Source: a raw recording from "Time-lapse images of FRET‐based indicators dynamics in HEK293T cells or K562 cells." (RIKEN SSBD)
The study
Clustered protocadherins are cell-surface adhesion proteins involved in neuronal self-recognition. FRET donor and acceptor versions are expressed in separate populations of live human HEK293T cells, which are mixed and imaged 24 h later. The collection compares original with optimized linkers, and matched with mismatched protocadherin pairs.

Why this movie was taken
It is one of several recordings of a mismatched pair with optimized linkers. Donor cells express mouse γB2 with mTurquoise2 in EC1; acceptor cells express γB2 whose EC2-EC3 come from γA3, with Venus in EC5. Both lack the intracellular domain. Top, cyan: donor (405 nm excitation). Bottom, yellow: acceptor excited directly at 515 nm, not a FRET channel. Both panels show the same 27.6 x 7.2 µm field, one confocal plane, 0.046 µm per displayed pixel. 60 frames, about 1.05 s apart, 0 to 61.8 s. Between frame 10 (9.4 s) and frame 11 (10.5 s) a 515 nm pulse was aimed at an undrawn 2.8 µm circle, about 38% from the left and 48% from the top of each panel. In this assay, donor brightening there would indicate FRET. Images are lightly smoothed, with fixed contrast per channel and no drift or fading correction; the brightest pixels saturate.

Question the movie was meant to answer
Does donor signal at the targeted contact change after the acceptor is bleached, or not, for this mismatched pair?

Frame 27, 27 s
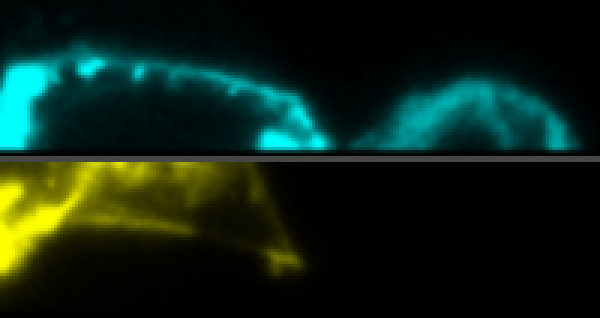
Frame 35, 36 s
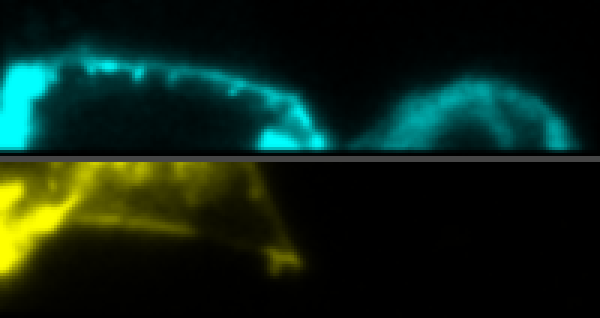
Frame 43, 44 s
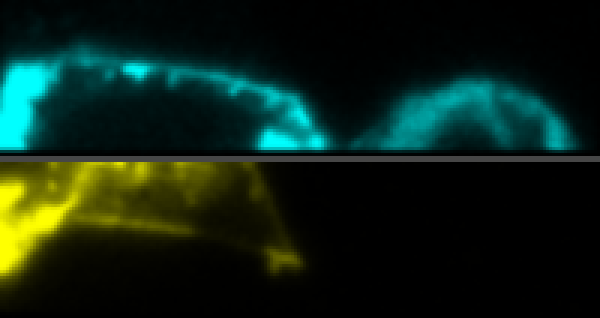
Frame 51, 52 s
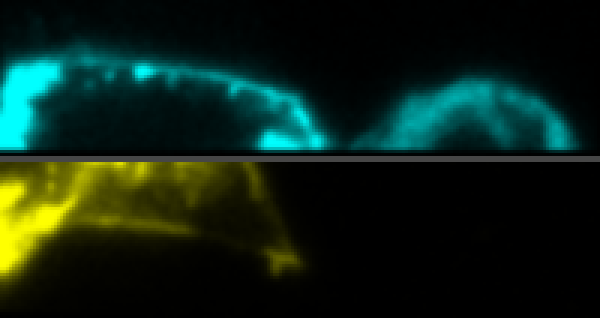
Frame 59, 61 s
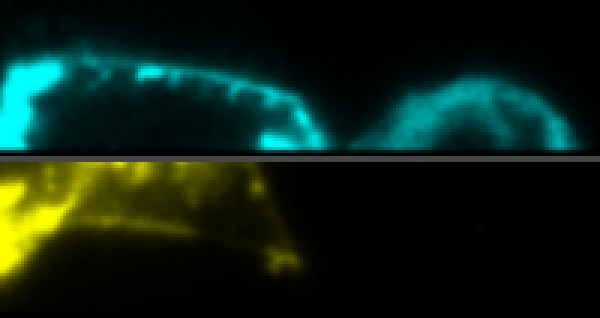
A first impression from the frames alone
A tubular carrier leaves the store, reaches the contact in seconds, then creeps along beneath the membrane without visibly delivering its cargo. The frames show a lobe of the store drawing into a finger at 21-22 s, spanning to the contact at 24 s, and becoming a separate bright body by 26 s. That body then flattens and moves along the contact until about 57 s, staying compact and bright, and the membrane it passed is not left brighter. Post-Golgi carriers are known to fuse soon after reaching the surface in many cells; a carrier sliding for more than 30 s suggests a fast microtubule phase followed by slow cortical search or tethering. The two-mode reading is inference. It matters because delivery, not only binding, sets how much protocadherin is at a contact.

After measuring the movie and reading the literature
Adhesion-protein package slides along a cell contact
In one cell, a bright, micrometre-sized package of fluorescent protocadherin broke away from a larger bright mass, reached the contact with a neighbouring cell in about five seconds, and slid two to three micrometres along it for half a minute without measurably brightening the membrane, though it shed faint pieces beneath it.

First the limits. Fusion, organelle identity and motor cannot be tested in these files, which have no z-stack, marker or pH sensor. The full event occurs once: 1 cell, 1 of 6 movies.

What is seen is clear. Away from the bleached circle, a finger grows from a very bright donor mass at about 21 s, bridges the cytoplasm to the contact by 24 s and breaks away; by frame 26 a dark gap separates it from the mass. The body moves about 2.5-3 µm along the inner side of the contact, merges with and passes a fixed spur, and slows to a creep. Neighbouring spurs stay put, and Venus does not travel with it, so drift and bleed-through do not explain it. Another spot was creeping the same way before the bleach.

The claim of no visible delivery survives a control, in a narrower form. The membrane line behind the body keeps 0.91-0.92 of its early brightness, as control stretches do (0.90-0.93). Simulated full release would have shown; about 10% would not, nor 30% with fast diffusion. Against a perfectly intact body, the layer just beneath the membrane behind it is 22-48% brighter at two of three positions, so pieces were shed there, and the local donor excess falls late in the movie by an amount that fading may or may not explain. The body is near saturation.

The reader's two transport modes are weak: speed falls gradually, 0.23 to 0.11 to 0.06 µm/s. Nor is a post-Golgi carrier shown. A late endosome, lysosome or recycling tubule fits as well; protocadherin gA3 occupies multivesicular bodies with tubules in HEK293 cells (PMC4660814), though this construct lacks the cytoplasmic domain. The parent mass is saturated, cut by the edge and partly overlaps Venus, so a membrane fold remains possible, about one in five.

Of five other movies none repeats the event. One mismatched recording has a spot that runs at 0.56 µm/s and parks for about 17 s while losing some signal. The other four show no travel along the contact. No link to binding specificity follows.

The source paper reports only FRET efficiencies for these recordings in the parts read (PMC8593154). The nearest work opened is on Rab6 secretory vesicles, most of whose tracks lack processive runs (PMC7710357). What is left as new is one live example with protocadherin at a contact: real, but ordinary in kind.

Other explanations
1. Endosome, lysosome or recycling tubule instead of an outbound carrier (about 0.4, inside the best reading). For: micrometre size, tubular birth from a very bright mass, no bulk fusion, acid-tolerant mTurquoise2 (established knowledge); full-length gA3 sits in multivesicular bodies and tubules in HEK293 cells (PMC4660814). Against: this construct lacks the cytoplasmic domain carrying the mapped motif. Test needed, not possible here: markers or a pH-sensitive tag.
2. Donor surface fold, ruffle or filopodium, or neighbouring donor membrane, crossing the plane (about 0.2). For: one plane; the mass could be a thick contact; saturated donor borders occur in sister movies. Against: breaks free as a body on the cytoplasmic side while neighbouring spurs stay fixed. Test needed, not possible: z-stack.
3. ER tubule or sheet sliding (about 0.05). Against: much brighter than the reticular haze and breaks free.
4. Artefact of drift, repeated frames, bleed-through or display (under 0.03). Against: checks.
5. Partial delivery hidden by diffusion and saturation. Release of about 10% cannot be excluded, nor 30% if diffusion is fast; bulk release is disfavoured.

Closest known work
Nearest opened: PMC7710357 (passages): HeLa Rab6 secretory vesicles carried by KIF5B/KIF13B; under 10% of tracks contain processive runs, and fusion is scored by TIRF. Same: carriers travel to the periphery and spend much time not running. Differs: marked vesicles, not a large protocadherin body at a cell-cell contact.
PMC6605799 (passages): post-Golgi carriers use microtubules and fuse at hotspots near focal adhesions. Differs: fusion is the end point and not at cell contacts.
PMC4660814 (passages): protocadherin gA3 in multivesicular bodies and tubules in HEK293. Same: tubular protocadherin organelles. Differs: EM and static imaging in the passages read, full-length protein, no live motion.
PMC8593154 (opened): same constructs and data, no trafficking analysis.
PMC5399970 (cortical microtubules and exocytosis): seen in search, not opened. Grigoriev 2011: seen only as a reference title.
Left as new: one live example of a large unmarked gB2 body sliding along a contact with most cargo retained.

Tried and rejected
Drift, repeated frames, Venus bleed-through, co-travelling Venus and a bleach-triggered start were tested and not supported. A discrete fast-then-slow switch was tested by piecewise speeds and not clearly supported. "The membrane dims behind the body" was withdrawn: control ridges fade as much. Thresholded tracking merged body and mass or body and spur, so edges and baseline-subtracted excess were used; store-edge values at f28-30 are wrong because the body was taken for the mass. Exact cargo conservation could not be measured (near saturation, spur overlap). Searches for sliding carriers at cadherin or protocadherin contacts gave no direct match.
PROJECTION: speeds, gap and ridge values come from single frames or short averages of one confocal plane. The maximum projection across the contact in the kymograph could merge separate objects, but the single frames show the same body. Smoothing (0.8 raw pixel) could hide gaps or thin links, and movement through the plane could mimic separation.

